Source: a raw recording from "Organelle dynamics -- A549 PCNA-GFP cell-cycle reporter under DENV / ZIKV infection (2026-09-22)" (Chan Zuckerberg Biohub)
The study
A549 human lung adenocarcinoma cells, endogenously tagged with PCNA-GFP, were left uninfected or infected with Dengue or Zika virus at MOI 5 (70,000 cells seeded per well) and filmed live in 3D on the mantis label-free and light-sheet microscope. The collection pairs a cell-cycle reporter with label-free imaging; 28 fields were filmed per condition.

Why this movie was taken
It is one field of the Dengue well (C3), not chosen for what it shows. Left panel: fluorescence, white = PCNA, a reporter of DNA replication foci in S phase. Right panel: phase of the same field, one plane. No channel reports which cells are infected. There are 91 frames, 30 min apart, from 3 h to 48 h after infection; virus was added before filming. Scale 0.227 µm per pixel. The fluorescence is a projection that may not span the cells' whole depth, shown with gamma 0.55 and fixed contrast; the brightest parts can saturate. Bleaching, drift and focus are not corrected. Fields of one well can overlap, so they are not independent replicates.

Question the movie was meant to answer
Do the PCNA signal, cell division, cell shape and cell number change over time in a Dengue-exposed culture, and if so when and in which cells?

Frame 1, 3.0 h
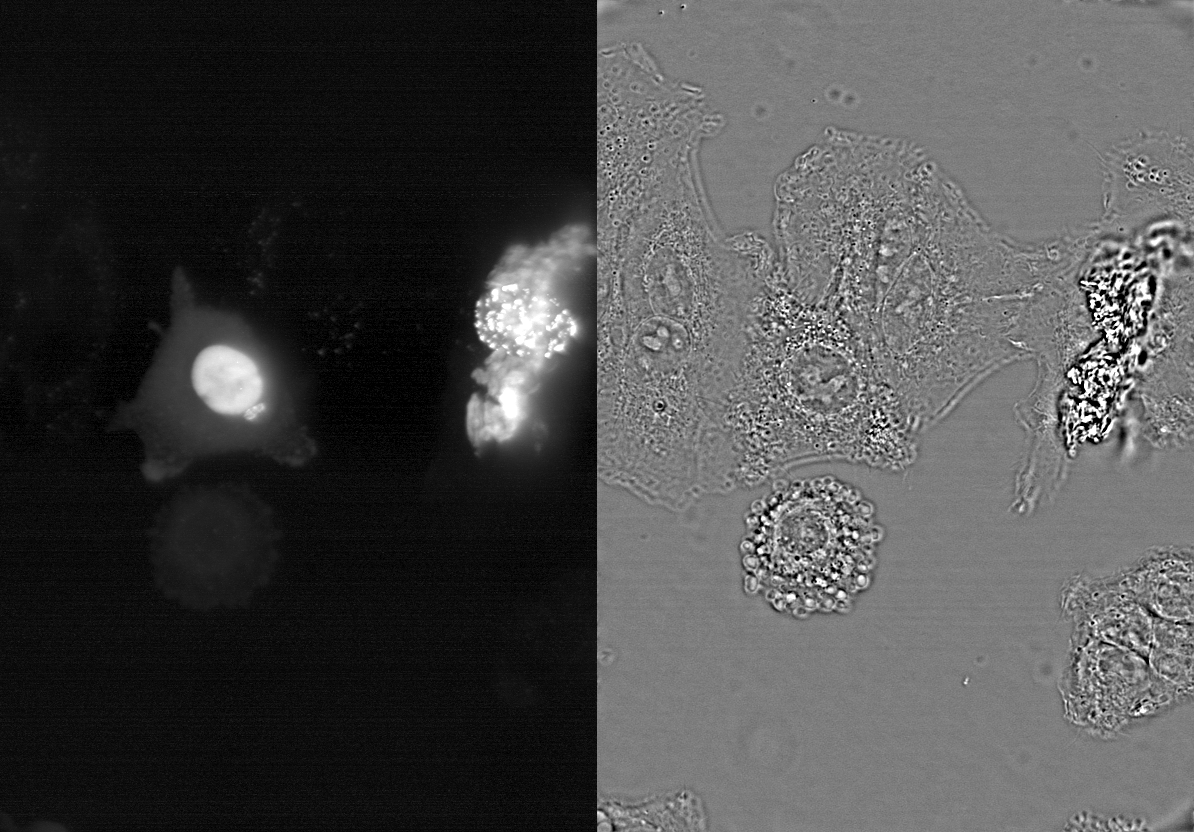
The system is a sparse culture of A549 lung epithelial cells exposed to Dengue virus. PCNA is the sliding clamp that holds DNA polymerases on the template; in S phase it normally gathers into replication foci, while in G1 and G2 it is diffuse in the nucleus, and at mitosis it spreads through the cell. Dengue is an RNA virus that replicates on ER membranes in the cytoplasm, so any effect on the cell cycle would be indirect. The movie asks whether replication, division, shape or survival change, but nothing here marks which cells are infected.

At 3 h, probably during entry or early translation, most cells are flat and spread, with intact nuclei and nucleoli. One of them has clearly PCNA-bright chromatin: its signal is nearly even, dimmer over nucleoli and weak in the cytoplasm, without clear foci. That fits G1 or G2, though early S is possible. A round, nucleus-sized field of large bright specks overlaps an intensely bright, refractile clump; it is probably a second PCNA-positive nucleus in S phase, while the irregular clump is probably dead material. Most other nuclei are dark, so the reporter is probably expressed unevenly and can follow few cells. Below the first bright cell, a rounded cell covered in blebs still has a nuclear outline, so it is either stressed or poorly attached rather than mitotic.

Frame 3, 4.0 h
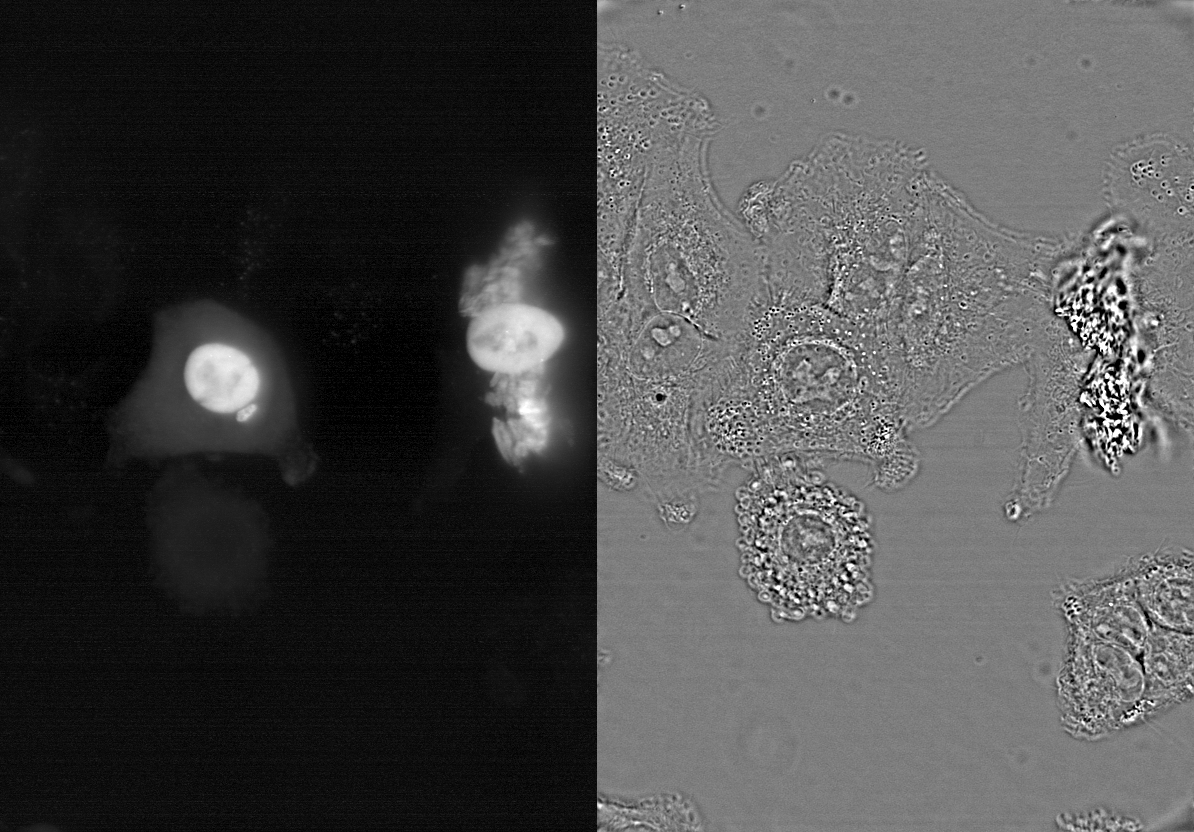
The second PCNA-positive cell finishes DNA replication in this hour. At 3 h its nucleus holds many large, bright foci; by 3.5 h only a few remain in an otherwise even nucleus, and by 4 h PCNA is smooth and dimmer over the nucleoli. Large foci that vanish this fast fit late S, when the last heterochromatin is copied and the clamps are unloaded, so the cell has probably entered G2. The bright clump that overlaps this living nucleus stays irregular and is still probably debris. S phase probably began before or near virus addition, so this shows only that exposure did not stop its completion.

The first PCNA-bright cell gains no foci, which still fits G1 or G2; the small PCNA-positive body beside its nucleus is probably a micronucleus. It retracts a protrusion, while the blebbed cell keeps its nucleus and blebs. No cell divides.

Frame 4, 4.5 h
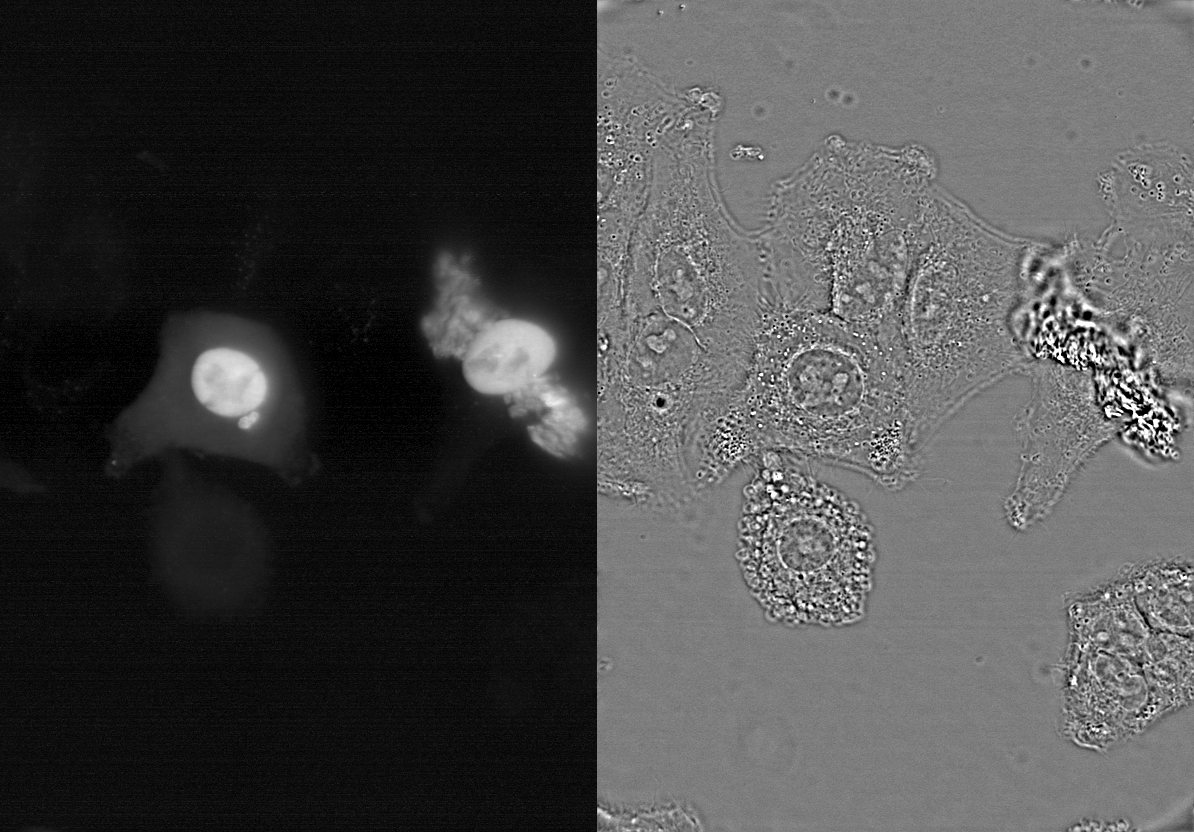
The cell that just finished S phase now has almost evenly distributed PCNA, dimmer only over its nucleoli, with one or two faint specks left. The foci have not returned, which supports entry into G2.

Its nucleus turns within half an hour, and the bright clump on either side turns with it, by a similar amount and in the same direction. The clump is therefore probably stuck to this cell or partly engulfed by it, and carried by its cytoskeleton, rather than being loose debris. What it is made of remains unknown.

The first PCNA-bright cell still lacks foci in its main nucleus. Its micronucleus stays clumpy, perhaps from uneven chromatin or delayed replication, though the frames cannot separate these. The cell reshapes its lower corners, extending one and flattening the other. The blebbed cell becomes less round and more angular, touching its neighbour above, perhaps as it begins to spread. These shape changes look like ordinary motility, and no cell rounds up for mitosis.

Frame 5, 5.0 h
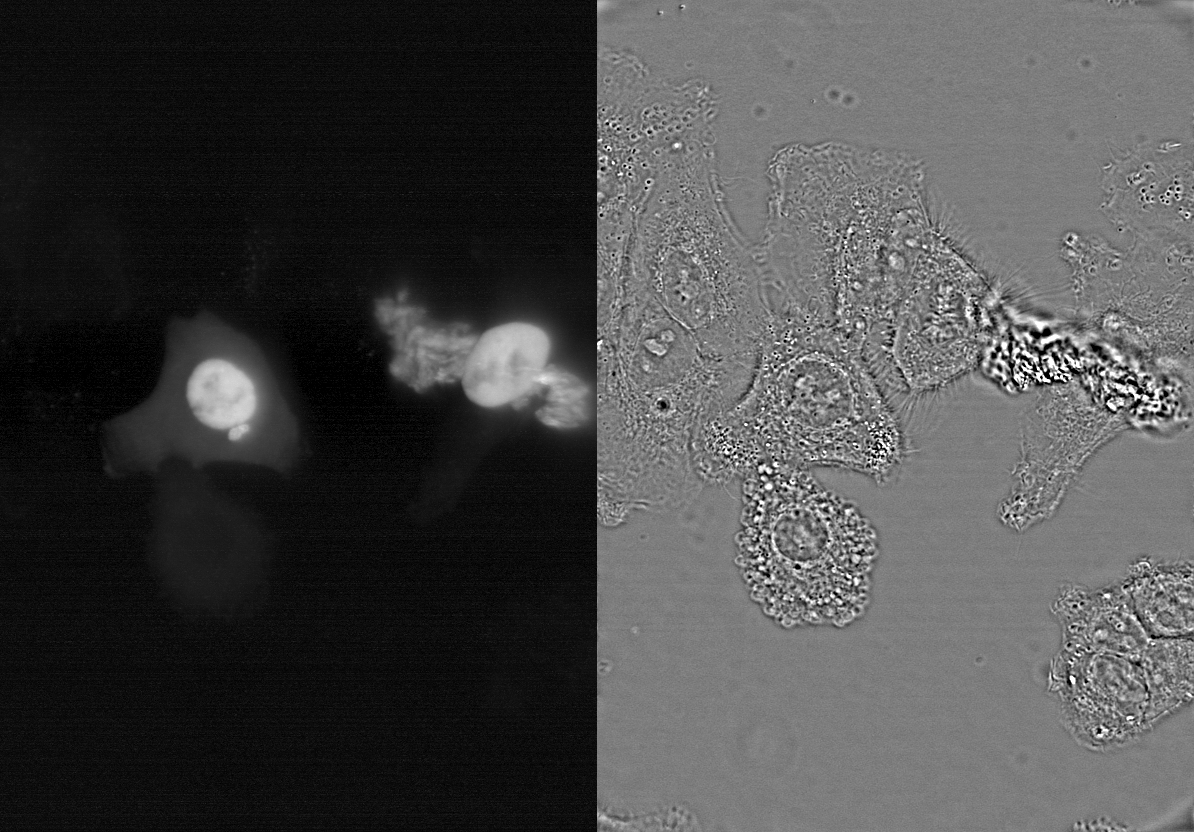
Several cells contract at once. The unlabelled cell between the two PCNA-bright cells pulls in its broad lamella within half an hour, leaving fine retraction fibres across the vacated ground, probably membrane tethers still anchored to the substrate. The first PCNA-bright cell also narrows at its top and shows fibres at a lower corner. Raised actomyosin contractility or loosened adhesion would explain this. The contracting unlabelled cell might be starting to round for mitosis, but it stays flat with nuclear outlines visible. Illumination or handling stress is as plausible as an early virus effect.

The clump's near end touches the retracting cell and swings toward it, while the G2-like nucleus turns the same way. The neighbour may therefore be towing the clump, so the carrying cell's own cytoskeleton need not drive this turn.

Neither PCNA-bright main nucleus regains foci, and the micronucleus persists. The blebbed cell has not spread as I suggested; blebs still ring its margin.

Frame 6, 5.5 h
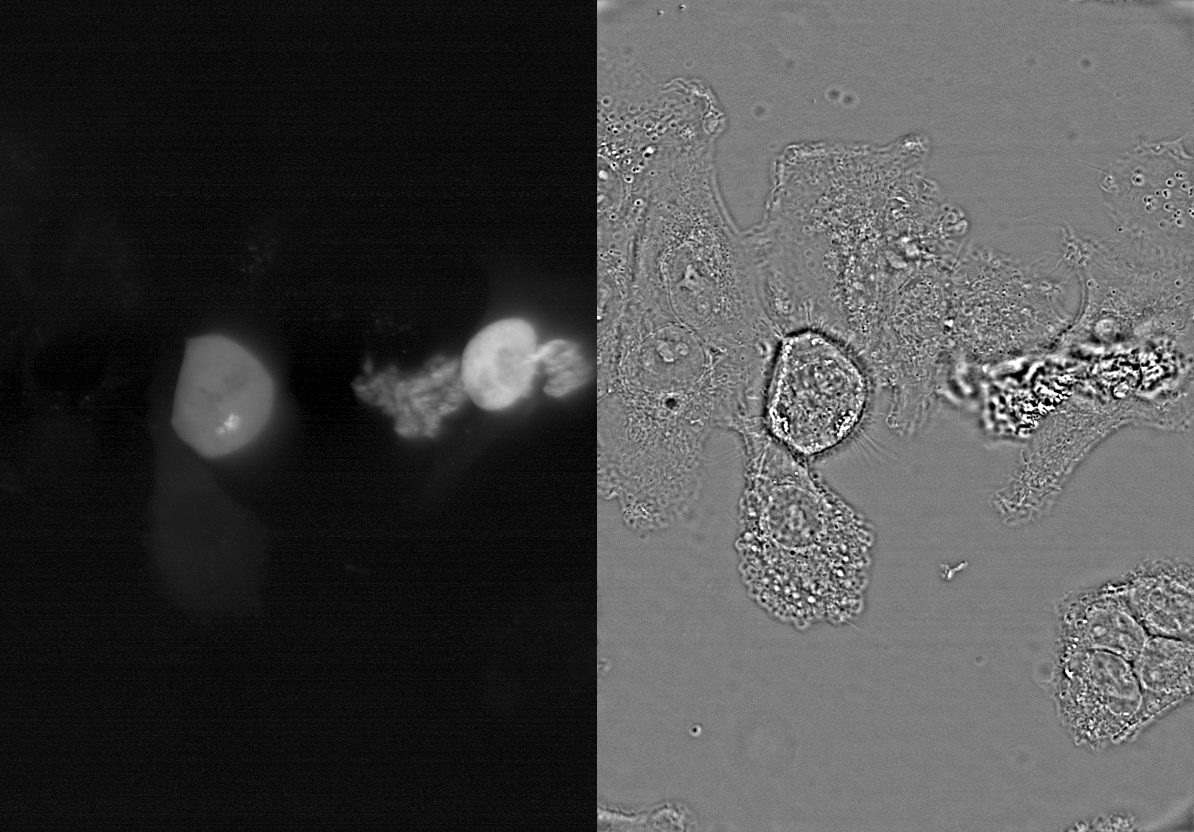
The first PCNA-bright cell enters mitosis, so it was in G2, and the G1 option is now excluded. Within half an hour it rounds up, leaving retraction fibres, and PCNA spreads evenly through the whole cell. The nuclear envelope has therefore broken down; faint dark patches are probably condensed chromosomes that exclude the clamp, with no clear metaphase plate yet, which suggests prometaphase. Exposure has not blocked this cell's mitotic entry.

One ragged PCNA cluster stays bright where the micronucleus lay. It probably holds clamps still loaded on micronuclear DNA, favouring delayed replication; in other cells, micronuclei can reach mitosis under-replicated and their chromosomes then fragment. An intact micronuclear envelope trapping PCNA is also possible.

The contracted unlabelled neighbour spreads again, so its retraction was not mitotic rounding. The clump's near end swings away as it advances, perhaps pushed. The blebbed cell tapers toward the ground its rounding neighbour vacated. The other PCNA-bright nucleus remains G2-like.

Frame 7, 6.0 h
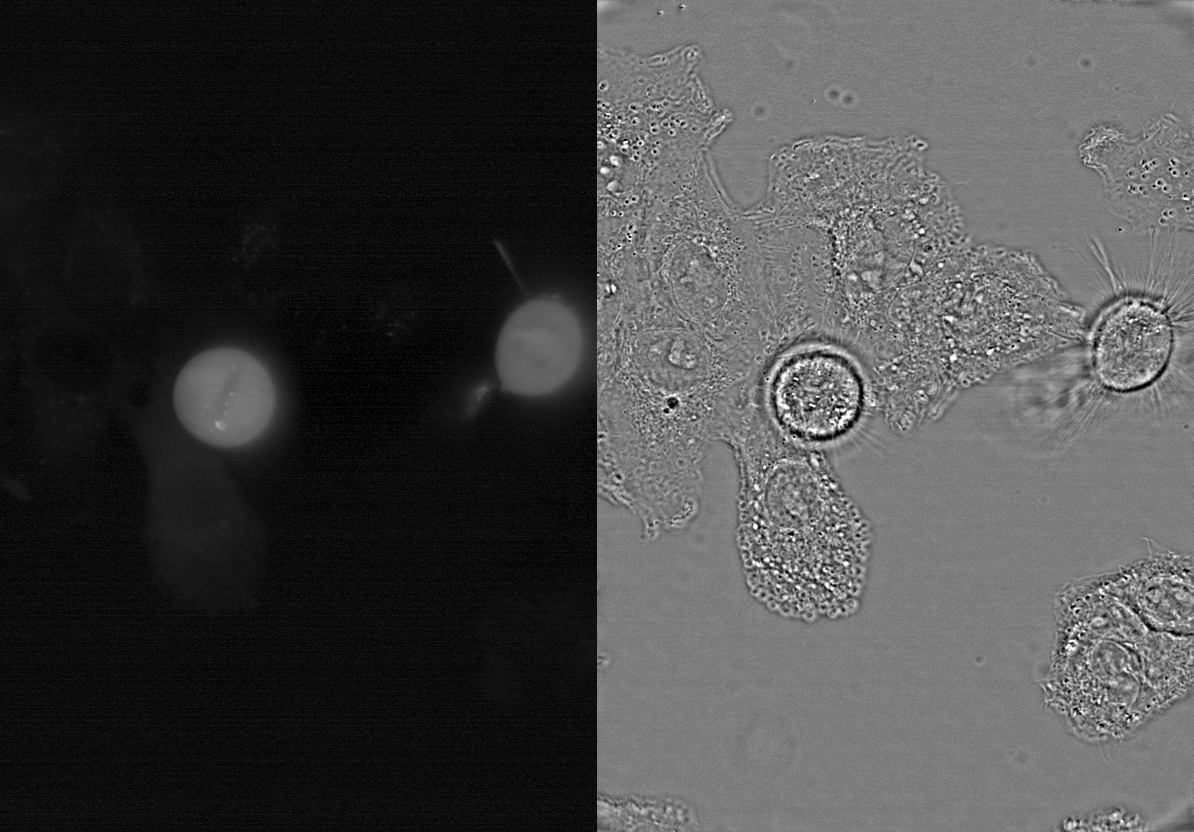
Both PCNA-bright cells are now in mitosis. The second rounds up within half an hour, leaving long retraction fibres, and its PCNA spreads from the nucleus through the whole cell, so its envelope has broken down. Faint darker bands lie on either side of a slightly brighter strip; they are probably condensed chromosomes, perhaps two sets already separating in early anaphase, though the contrast is too weak to be sure. Because its last foci vanished around 3.5 to 4 h, its G2 lasted roughly two hours, so Dengue exposure imposed no long G2 delay here.

The first cell reaches metaphase or close to it: a narrow PCNA-poor line crosses the now spherical cell, where aligned chromosomes exclude the clamp. The micronuclear cluster has shrunk to one end of this line, with small PCNA puncta along and beside it. These may be dispersing under-replicated micronuclear fragments, or clamps retained on other chromatin.

The clump is blurred and mostly lost from the signal. The rounding cell probably lifted it out of focus, supporting attachment, though partial detachment is possible. The unlabelled neighbour extends toward the vacated ground.

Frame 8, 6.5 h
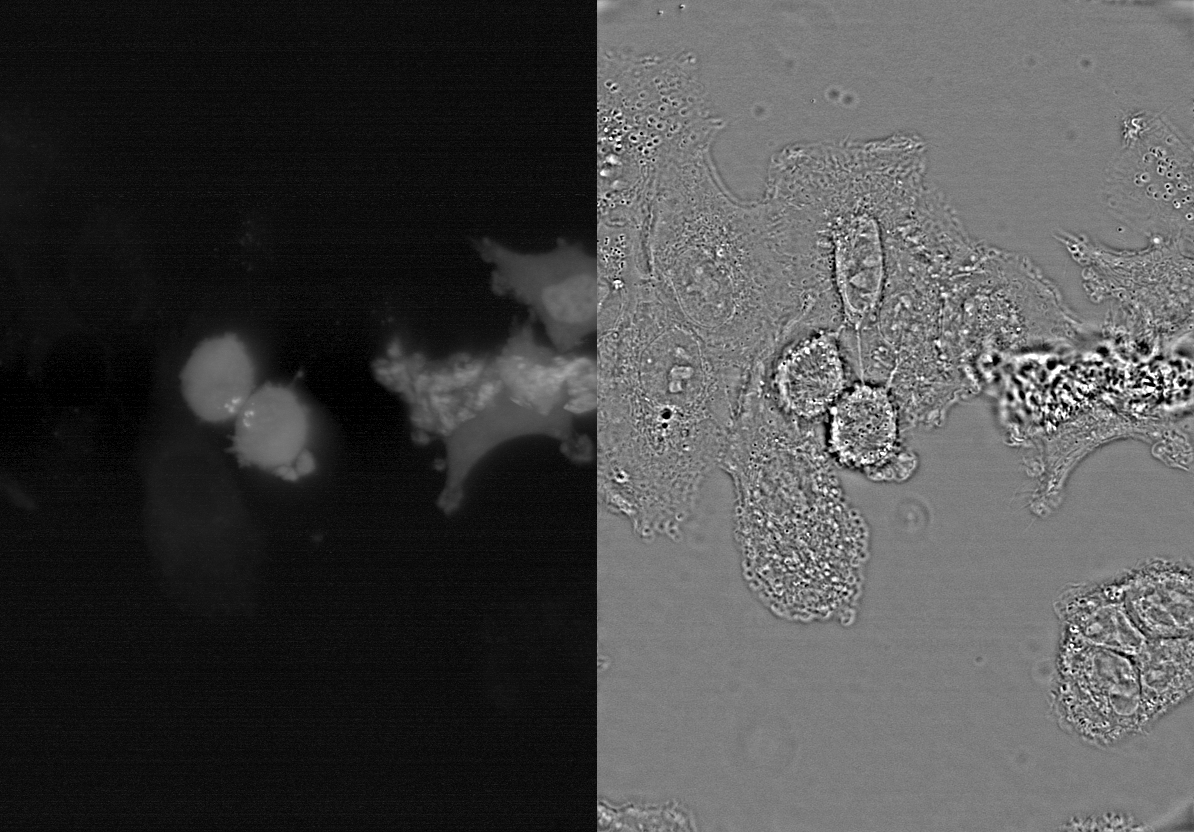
Both PCNA-bright cells have gone through anaphase, so Dengue exposure blocked neither division. The first cell has split into two rounded daughters. PCNA still fills each of them without a distinct nucleus, so they are probably in telophase or cytokinesis, before nuclear import resumes. Blebs and ruffles on the lower daughter suggest an active cortex. PCNA puncta now sit in both daughters, near their shared contact, so the cluster has been divided between them. Lagging fragments of the under-replicated micronucleus would explain this position, but no DNA marker confirms it; in other cells, fragments from ruptured micronuclei mostly stay clustered and pass to a single daughter (PMC10307639), so the split weakens that reading a little.

The second cell has overtaken the first. It appears to have produced two daughters that are already spreading. The upper one has a PCNA-enriched nucleus with cytoplasmic PCNA remaining, consistent with a rebuilt envelope and early G1. The lower daughter's nucleus is obscured by the clump, which also hides any link between them. The second cell was therefore probably near or just past anaphase onset at 6 h. The clump is sharp again over the lower daughter, favouring continued attachment.

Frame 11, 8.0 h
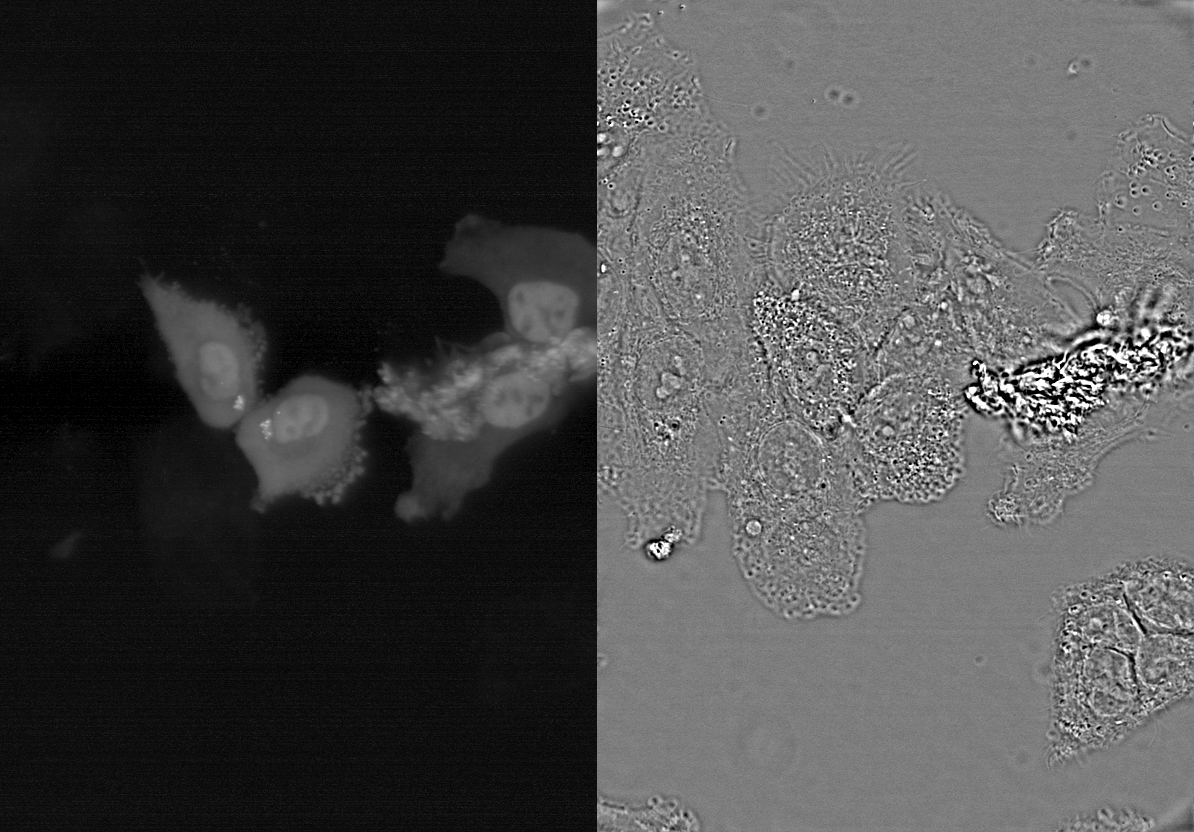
The daughters of both divisions rebuild nuclei and respread, as expected on entry into early G1. In the first pair, faint PCNA-enriched nuclei appear by 7 h, then become smoother and clearer by 8 h as nuclear import resumes, although much PCNA is still cytoplasmic. The second pair remains ahead: both nuclei contrast strongly with the cytoplasm, with dark nucleoli and no replication foci. The lower one is visible beside the clump from 7 h, confirming two daughters.

The puncta in the first pair stay bright and lie mostly outside the new main nuclei. That favours micronuclear DNA, still carrying clamps or trapping PCNA, inherited by both daughters; persistent PCNA aggregates remain possible.

Both daughters spread, with small blebs fringing their margins. The unlabelled cell above them retracts its broad lamella between 7.5 and 8 h, leaving fibres, and its nuclear outline is lost. It may be entering mitosis, but its similar retraction at 5 h reversed.

